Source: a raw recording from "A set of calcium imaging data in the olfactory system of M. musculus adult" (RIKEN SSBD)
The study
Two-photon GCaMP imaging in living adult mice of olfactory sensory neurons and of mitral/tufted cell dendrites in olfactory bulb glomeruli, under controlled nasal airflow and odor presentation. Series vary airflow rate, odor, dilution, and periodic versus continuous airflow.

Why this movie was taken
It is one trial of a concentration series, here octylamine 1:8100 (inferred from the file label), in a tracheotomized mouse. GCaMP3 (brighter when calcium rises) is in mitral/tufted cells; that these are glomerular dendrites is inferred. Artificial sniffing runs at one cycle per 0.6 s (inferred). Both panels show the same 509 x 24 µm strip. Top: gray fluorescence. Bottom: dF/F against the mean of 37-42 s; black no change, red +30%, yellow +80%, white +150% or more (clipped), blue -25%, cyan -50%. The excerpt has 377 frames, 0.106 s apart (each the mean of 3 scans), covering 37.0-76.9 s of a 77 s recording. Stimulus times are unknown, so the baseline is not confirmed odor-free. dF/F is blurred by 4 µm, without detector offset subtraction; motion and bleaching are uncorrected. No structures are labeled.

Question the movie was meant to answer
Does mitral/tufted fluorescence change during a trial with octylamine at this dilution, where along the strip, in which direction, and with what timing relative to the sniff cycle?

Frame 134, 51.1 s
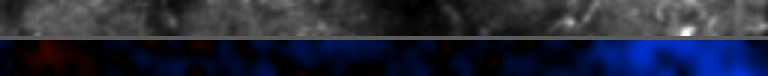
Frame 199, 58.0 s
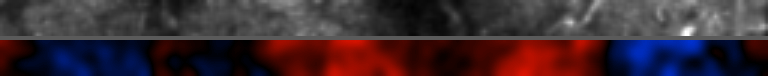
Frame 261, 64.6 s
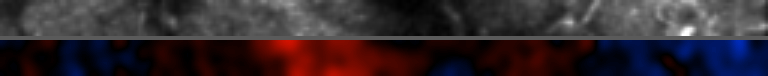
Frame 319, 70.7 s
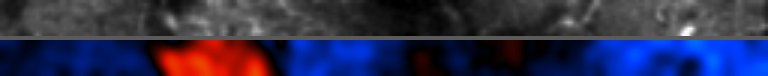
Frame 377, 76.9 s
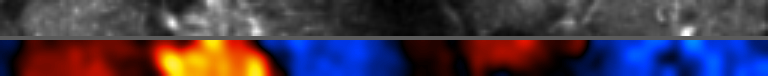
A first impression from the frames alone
Sniff pulses at the edge stay enlarged for about 8 s after the sustained response ends. Seen: before 55 s the edge pulses weakly around or below reference. From 55.2 to 62 s it is raised, with the level sagging. After about 62 s the pulses become large and regular (about 20% trough to peak, against 12-13% late in the response), and the kymograph shows about 13 such cycles until the arrest at 70.1 s. The other excited zones had largely quieted. Inference: recent strong drive may have raised the gain of sniff-coupled input, for example by release from inhibition or recovery from adaptation. Lingering octylamine, a sticky amine, is a simple alternative.

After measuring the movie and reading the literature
Sniff pulses stay larger after presumed odor end
In one trial, one smell-relay region of a mouse's brain showed calcium pulses about 1.7 times larger for twelve sniffs in a row after other presumed odor effects faded; the cause was not tested, and leftover odor could explain it.

What could not be tested comes first. There is no record of odor at the nose, no odor-free trial, no other movie and no stimulus log. The pulses can be measured; why they grew cannot be settled here.

Glomerular dendrites of mitral/tufted cells can follow the rhythm of air moving through the nose even without odor (PMC3027679). In this trial one zone, about 180-265 um along the strip, pulses with the 0.6 s artificial sniff from the start. A presumed odor response begins at 55.2 s and changes abruptly near 62 s.

Seen: all 12 of 12 complete cycles after 62 s are larger than all 30 of 30 before the response (0.187 +/- 0.011 against 0.110 +/- 0.012 dF/F; late in the response 0.116). Every one of the zone's 43 columns shows it, and 8 of 213 columns elsewhere, 7 of them on its borders. Frame averaging does not create it: constant pulses sampled in the same way keep their size. Nor does an indicator that brightens more steeply at high calcium: at matched level, pulses are 0.117 during the response and 0.184-0.199 after it. Motion and clipping are negligible. The excerpt omits the first 37 s, so earlier stimulation is unknown; the slow shrinking of pulses before 55 s shows that the reference was not steady.

Two details change the first reader's picture. Pulses were not enlarged late in the sustained response; they stepped up when it changed, as the left zone's suppression lifted within a cycle or two. And the zone did not return to rest: its troughs stayed at +0.04 against -0.10 before, and its mean was as high as late in the response. The pulse also stayed early, at about 116 degrees, between air (138) and odor (83). The neighbors are mixed: the left zone regained its former pulse size, while the bright right zone stayed at 0.53-0.74 of it.

Inferred: a state between air and odor in both level and timing favors residual odor at a sensitive glomerulus, with adaptation or inhibition partly lifted (about 50%). A neural after-effect (about 28%) is favored by the nearly flat 8 s plateau and prompt recovery elsewhere. An unlogged stimulus change (about 17%) fits the phase shifts shared by several zones and the altered right zone.

The likely source paper could not be opened. The nearest paper opened, PMC13066794, reports post-odor activity in these dendrites, but inverted; here the excited zone stays excited. Only the sniff-by-sniff enlargement is left as possibly new, from a limited search. A photoionization trace with odor-free trials would decide, and receptor-axon imaging would place any after-effect before or after the synapse.

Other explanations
1. Neural after-effect: recent strong drive raises this glomerulus's response to clean airflow (release from inhibition, recovery from adaptation, or excitability). About 28%. For: abrupt start when other odor effects stop; flat plateau. Against: raised troughs and partly odor-like phase also fit remaining odor; no clean-air comparison; the slow fall of pre-odor pulses shows the airflow response drifts without a known cause.

2. Unlogged stimulus change near 62 s (odor, flow or dilution switched, not ended). About 17%. For: stimulus times unknown; pulses in the left, edge and bright-right zones all advance in phase at 55 s and partly or fully revert after 62 s; bright-right pulses end smaller than before. Against: the left zone's pulse returns to its pre-odor amplitude (ratio 0.98-1.05) and, within scatter, phase.

3. Global sniff-strength increase. Under 3%: left zone unchanged, bright-right smaller.

4. Motion, focus, bleaching, clipping, frame averaging or level-dependent indicator gain. Under 3%.

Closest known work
Nearest opened: PMC13066794 (passages read). Same: M/T glomerular dendrites, calcium imaging, odor-specific activity after odor offset. Differs: awake mice, odor timed by photoionization detector, and the OFF pattern is inverted relative to ON, whereas this excited zone stays excited. What is left as new is only the sniff-by-sniff enlargement with machine-driven sniffing, and only if odor had really gone.

Patterson, Lagier & Carleton 2013 (PMC3761593; not openable; title only): odor representations 'persist as an odor afterimage'. Content not checked; may be closer.

PMC3610170 (passages read): sniff-triggered M/T transients habituate during odor; sniff bursts at offset can look like responses. Here sniffing is machine-driven.

PMC6397952 (passages read): some M/T responses depend on the previous sniff's concentration; sniff time scale, not an 8 s plateau.

PMC3027679 (passages read): airflow alone gives respiration-related M/T activity; explains the pre-odor rhythm, not its enlargement.

PMC7378796 (passages read): sniff-locked GCaMP signals; no post-odor enlargement in the passages seen.

PMC4672005 (passages read): adaptation and concentration change M/T responses similarly; relevant to the residual-odor reading.

PMC5719977 (opened) and PMC3432043 (opened): searched by keyword; no relevant passage found.

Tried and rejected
Global sniff increase, motion, clipping, frame averaging and level-dependent indicator gain: rejected. Decay across 8 s as a sign of washout: only a weak, non-significant slope. Spatial maps as a test of odor-like versus air-like pulses: not discriminating. Absolute dF/F from the gray panel: discarded, about 1.7x too high. My earlier statement that neighbors returned to their former rhythm: withdrawn, true of the left zone but not of bright-right. One search was refused for quota, so odor clearance from the nose was not searched.

